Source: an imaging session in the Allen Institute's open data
# A picture that drove this patch of visual cortex strongly was the one the mouse kept missing

Of eight photographs shown to one mouse, one drew a strong and recognisable response from the excitatory cells recorded in its primary visual cortex. The mouse earned water by licking whenever the photograph on the screen changed. Yet when the screen changed to this one, it usually ran straight on, licking on only 3 of 19 occasions while it was working. It caught all 39 changes to two other pictures that drove the same cells about half as strongly.

The cells therefore held information that the animal did not act on. What better matched its choices was the ratio of a picture's response when new to its response when repeated, although that match has weak points. The session also shows the circuit going quiet for about a second after each reward, and cells that fire just after a picture has gone.

## The circuit and the experiment

Layer 2/3 of primary visual cortex receives visual input largely through layer 4 and passes its output to higher visual areas. Its excitatory cells fire rarely and selectively, held in check by local inhibitory cells. Their responses weaken when a stimulus repeats, which is called adaptation. They also depend on whether the animal is moving or aroused.

This Allen Institute recording followed 127 excitatory cells, 175 µm deep, in a patch about 350 by 400 µm. The cells made the calcium indicator GCaMP6f and were imaged 31 times a second. "Activity" here means the summed size of their calcium events, a measure that favours bursts and misses many single spikes.

The mouse, a four-month-old female, watched a picture flash for 250 ms every 750 ms. After an unpredictable number of repeats the picture changed; licking too early postponed the change. Occasionally a flash was skipped. She had learned the task on other pictures and had seen these eight in only three earlier sessions. They are named here by their catalogue numbers, and "new" means that a picture has just replaced another. Five minutes of grey screen preceded and followed the hour of task, and a short film ended the session.

For 44 minutes she worked hard, running at about 40 cm/s, often licking too early, and reporting 118 of 148 changes with a median delay of about 300 ms. Then she faded, and she missed all 67 changes in the last 12 minutes. Comparisons with her choices use the working period unless stated otherwise.

## A few cells speak for each picture

A typical flash evoked a detectable event in just two of the 127 cells. Over the hour, 68 cells (54%) distinguished among the pictures. The median selective cell gave half of its response to one picture, but responded on only 7% of that picture's flashes. Six cells responded to their favourite more than half the time, and the five most active cells supplied 41% of all activity.

Many quiet cells were simply waiting for other stimuli. The film reliably drove 83 cells, including about half of those that had shown no preference among the pictures. Running alone did little. Before the task, with the mouse running at 44 cm/s in front of a grey screen, activity was 15% of its task level; on grey afterwards it was 36%.

Neighbours were only slightly alike. The picture preferences of selective cells correlated at about 0.05 to 0.1 within 50 µm and at about zero beyond 200 µm. Their flash-to-flash fluctuations were nearly independent at every distance.

Such sparseness probably arises because only a close match between picture and receptive field overcomes local inhibition. Other work shows that a few strongly responding cells can carry much of a natural image (Yoshida and Ohki, 2020, Nature Communications). Here the first 280 ms of activity identified the new picture on 68% of changes, against 12.5% by chance.

## The cells identified a picture that the mouse let pass

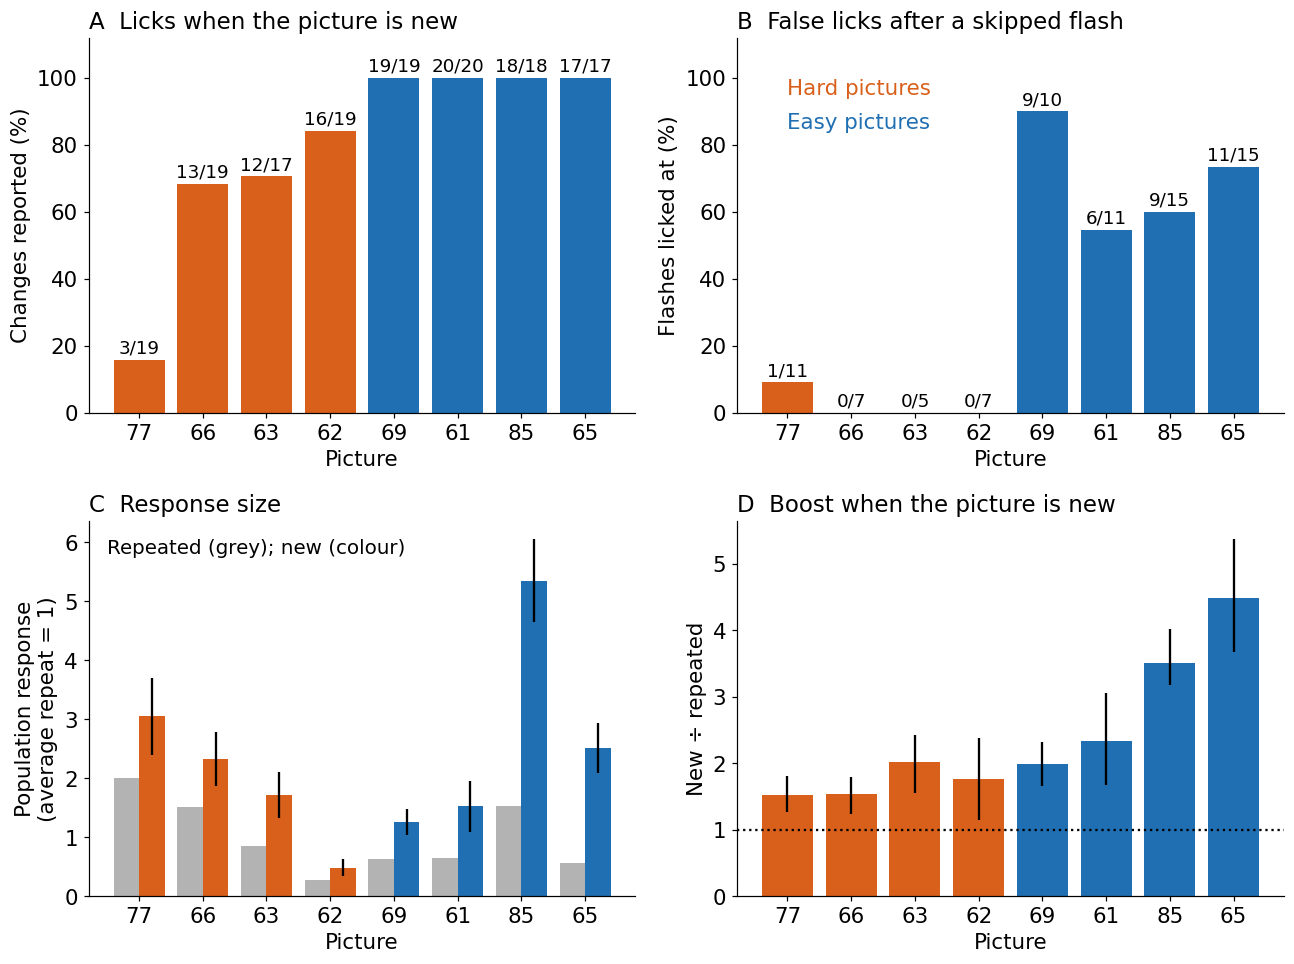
*Choices (A, B) and activity in the first 280 ms (C, D) for each picture while the mouse was working. Error bars show about one standard error.*

The pictures fell into two groups. Changes to four "easy" pictures were reported 74 times out of 74. Changes to four "hard" pictures were reported 44 times out of 74, and picture 77 was by far the worst. The failure ran in one direction: the mouse caught all 19 changes away from picture 77. Nor were her misses aborted attempts. She slowed by 35 cm/s on reported changes, but by only 3 cm/s on missed changes to picture 77, about as much as on any repeat.

The cortex responded well on those misses. Its response was 2.8 times that to an average repeated flash. Changes to pictures 61 and 69, which she never missed, reached only 1.5 and 1.3 times. The pattern of active cells identified picture 77 on 12 of the 16 misses, and pointed wrongly to it on just 1 of 129 other changes.

Picture 77 drew the most activity over the whole hour, but the largest early response to a change, 5.3 times an average repeat, came from picture 85, which she always caught. Across the eight pictures, the size of the response to a change bore no clear relation to success (rank correlation −0.14).

These misses cannot be blamed on the picture failing to reach the cortex. The likelier explanation is that the circuits which trigger licking weigh some other feature of the response, or listen to other cells. This patch views only a small part of the screen, and three cells supplied over half of its response to picture 77. That picture need not be a strong one for visual cortex as a whole.

## Easy pictures gained proportionally more from being new

The cells responded 2.3 times as strongly to a picture when it was new as when it had been repeating. This boost was uneven. It was 3.2-fold for the easy pictures (95% interval 2.6 to 3.7) and 1.6-fold for the hard ones (1.3 to 2.0). It ran from 1.5 for picture 77 to 4.5 for picture 65, and it ranked the pictures much as the mouse did (rank correlation 0.82). Only the ratio did so: in absolute terms, picture 77 gained at least as much from being new as pictures 61 and 69.

Licking and braking are unlikely to have produced the difference. It was already present in the first 150 ms, at 3.6-fold against 1.6-fold, before the wheel began to slow. Her readiness to respond may have contributed, since hard pictures gained 2.1-fold when she caught them and 1.4-fold when she missed them.

The probable mechanism of the boost is adaptation that is specific to the picture. Inputs used by a repeated picture weaken, while a different picture arrives through rested ones. Hu and colleagues (2021, PLoS Computational Biology) showed that a network with depressing synapses can solve this task. Like mice, it finds some changes easier in one direction than in the other. My guess is that pictures whose inputs adapt little give this mouse little sense of change.

Several results limit that reading. Pictures 65 and 85 account for most of the difference between the groups. Three cells supplied 69% of the extra response to easy pictures, and without them the contrast shrank to 2.3 against 1.6. The rank correlation fell below 0.5 when the response was measured as the number of active cells, or included activity after the picture ended. The surrounding mesh of axons and dendrites, which pools many more neurons, did not clearly rank the pictures in the same way.

After the mouse stopped working, the ordering disappeared: the boost was 1.2 for easy pictures and 1.7 for hard ones, both with wide uncertainty. The boost thus seems not to be a fixed property of each picture, and may depend on running or attention. With only eight pictures, and a measure chosen after seeing the choices, the link remains a hypothesis.

## A skipped flash left the cells quiet but drew false licks to easy pictures

When a flash was skipped, no cell showed a reliable rise in activity. Cells that normally responded well to that picture fell to about 1% of their usual response, so they did not replay the expected image. The mouse also ignored the gap, licking in 1 of the 69 cases in which she had not just been licking.

The picture's return was another matter. If it was an easy picture, she began licking on 35 of 51 occasions (69%), although nothing had changed. If it was a hard one, she did so on 1 of 30 (3%). On ordinary repeats the two groups drew similar rates of stray licks, 16% and 12%. The same four pictures thus stood out in a separate set of trials that played no part in defining the groups.

Licking after a gap is known in this task, and is what adaptation predicts: the longer pause lets inputs recover, so the old picture looks partly new (Hu and colleagues, 2021). This session adds that the error can depend almost entirely on which picture returns. Returning easy pictures evoked 1.9 times their usual response and hard ones 1.3 times, a difference within chance for so few trials. This recovery did not track her success picture by picture, and easy pictures evoked no more when she licked at them than when she did not. The behavioural evidence here is much firmer than the neural evidence.

## The circuit went quiet as the mouse began to drink

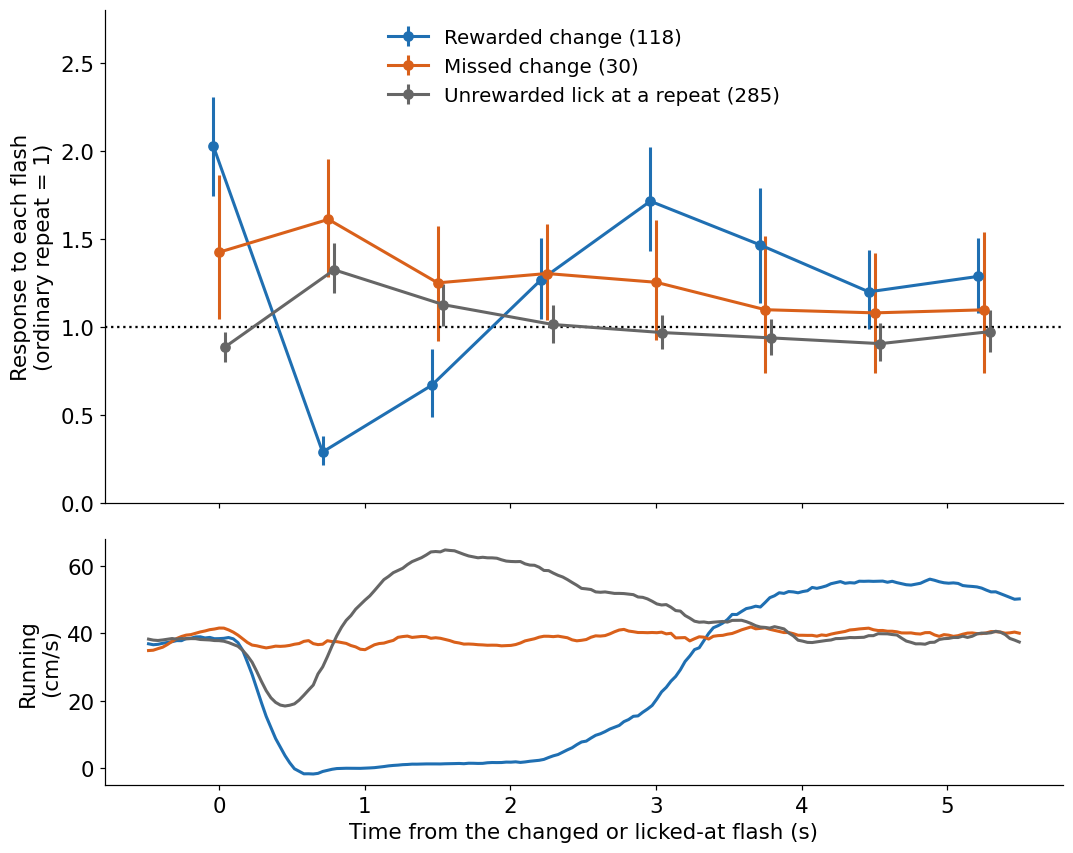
*Activity in the 500 ms after each successive flash began, relative to ordinary repeats of the same picture at about the same time in the session, with 95% intervals. Median running speed is below.*

After a reported change, the mouse stopped dead and drank. The next flash, 750 ms after the change, evoked only 29% of the ordinary response to that picture (95% interval 21 to 38%). The average number of responding cells fell from 2.5 to 0.8, and 35 of the 38 most strongly driven cells were reduced. The response recovered to 67% on the following flash. It overshot to 171% three seconds after the change, as she set off again.

This looks like very fast adaptation, but it is something else. After a missed change, the second flash evoked 161% of the ordinary response, no less than the change itself. After rewarded changes to the same hard pictures it evoked 34%. Cells that had been silent during the change were suppressed too, to 21%, so neither their own fatigue nor a saturated indicator explains it. The eye stayed open, and the drop was just as deep on the trials with least brain movement.

A brief unrewarded lick left no suppression: the next response was 132% of normal, though by then she had stopped licking and was speeding up. Standing still accounts for part of the effect. Flashes seen at rest, away from rewards, evoked 58 to 76% of the ordinary response, depending on the period. The dip after reward was deeper, and it had ended by 2.25 seconds, when she was still licking and barely moving.

Locomotion is known to raise visual responses in these cells and to alter the activity of their inhibitory neighbours (Pakan and colleagues, 2016, eLife). An abrupt loss of that support, plus some inhibition tied to the start of drinking, is a plausible cause. Reward, sustained licking and the sudden halt came together, so this session cannot separate them. Whatever the cause, much of the fall from a picture's first flash to its second reflected what the animal was doing.

## Cells fired in a repeatable order, some after the picture had gone

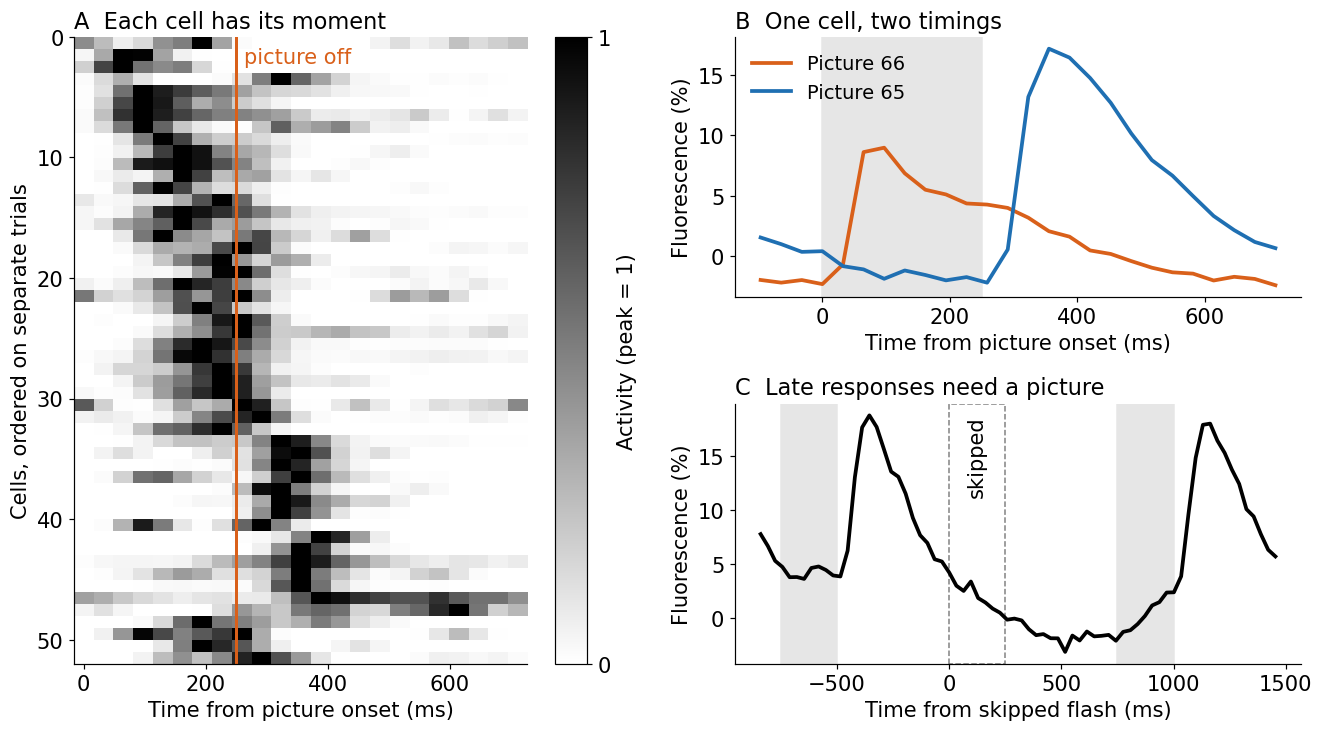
*A: responses of 52 selective cells to their preferred pictures. B: one cell's responses to two pictures. C: the average late response around a skipped flash. Grey bands mark pictures on the screen.*

A quarter-second flash set off a sequence that outlasted it. Among the 52 selective cells active enough to time, 35 peaked between about 60 and 290 ms after the picture appeared. Another 15 formed a second wave at 320 to 390 ms, which is 70 to 140 ms after it vanished. Two peaked later still. The order held across separate halves of the trials (rank correlation 0.75), with a median difference of 32 ms, the resolution of the recording.

The second wave was specific to the picture. Activity between 300 and 500 ms, with the screen already grey, identified the picture on 41% of flashes, over three times chance. Timing was not simply a trait of each cell. Of 13 cells with a large rise after a picture ended, six responded during the flash for a different picture. The late wave vanished when a flash was skipped, so it did not come from an internal clock following the rhythm.

The simplest account is that the return to grey is itself a stimulus. A region that darkens when a picture appears brightens when it leaves. A cell tuned to one arrangement of light and dark can therefore be excited by one picture's arrival and another's departure. Rebound from inhibition could contribute. Because every flash had the same length, a long fixed delay cannot be strictly excluded. Much of this wave came after the mouse's typical first lick, too late to have guided it.

Outright suppression was rarely visible. Five cells were less active during pictures than late in the grey interval, falling to 12 to 51% of their grey level, while 55 were more active. Inhibition of cells that are already silent would go unseen.

## As the pupil widened, some cells rose and others fell

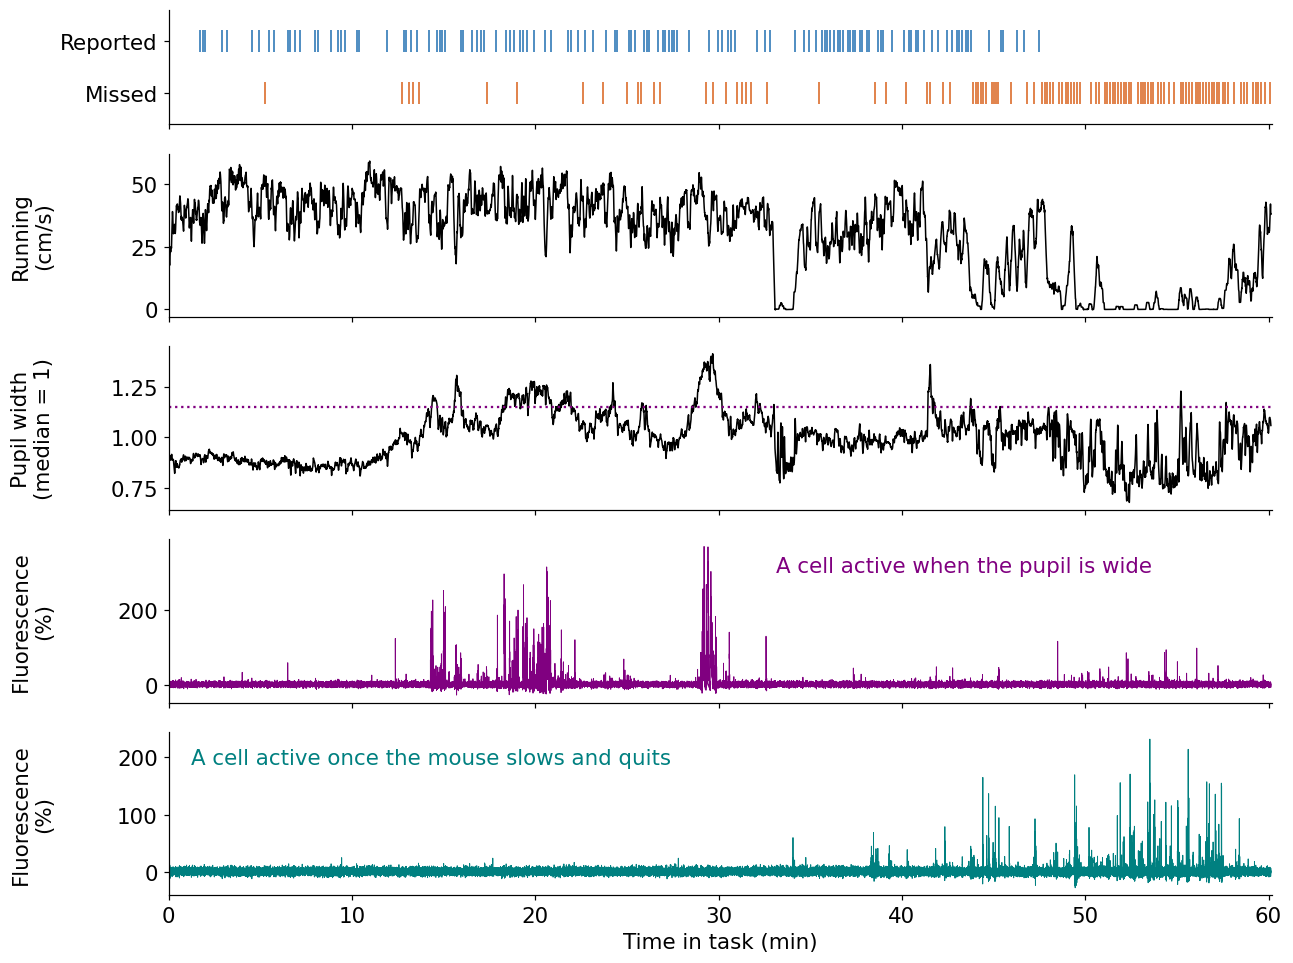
*Choices, running and pupil width over the hour, with two cells chosen as clear examples of changing participation. The dotted line marks a wide pupil, 1.15 times the median.*

This mouse's pupil, a common gauge of arousal, swelled and shrank over minutes while she ran steadily, ranging from about 0.84 to 1.36 times its median width. During running in the working period, pupil and speed were unrelated (correlation −0.05). That allows the two to be told apart.

The population's total response differed by about 10% or less between a wide pupil and a narrow one, a rough comparison because the pupil was narrow mainly in the first 13 minutes. Individual cells moved in both directions. Of 72 sufficiently active cells, 15 followed the pupil beyond what picture, speed and elapsed time explained, where about four would be expected by chance. Neither rises nor falls clearly predominated. Most of these effects were small and are convincing only as a group. Allowing for gaze direction left 13.

One cell behaved almost like a switch. It produced 72% of its activity during the 11% of flashes when the pupil was widest, and was then active with seven of the eight pictures. It turned on and off over several separate episodes, which slow drift of the microscope's focus would not produce, though it ignored one brief late dilation. Another cell produced 91% of its activity in the last 16 minutes, as the mouse slowed and quit. For a single late change like that, drift is harder to exclude, since the imaged field slid about 36 µm sideways during the session.

Quitting did not turn the circuit down. Repeated pictures evoked about 1.2 times as much activity after the mouse stopped working as before, although two cells accounted for the rise. The activity was somewhat less informative, identifying the picture on 46% of all flashes against 56%.

Neuromodulators acting on both excitatory and inhibitory cells could lift some cells over threshold and push others below it. An optical cause is also possible. A wider pupil admits more light, and light level shifts the balance of rod and cone input to this cortex (Rhim and colleagues, 2021, Scientific Reports).

## What this patch tells the rest of the brain

In this one mouse, a handful of layer 2/3 cells signalled which picture had appeared, and a second wave signalled which had just left. The strength of that message depended on recent history and, just after a reward, dropped by about two thirds. A strong, recognisable response did not ensure that the animal acted. One guess is that her licking depended on the proportion by which a picture's response recovered with rest, although she may simply have been readier to lick at certain pictures. If the guess is right, the pictures that another mouse misses should be those whose responses, across its visual cortex, adapt least.

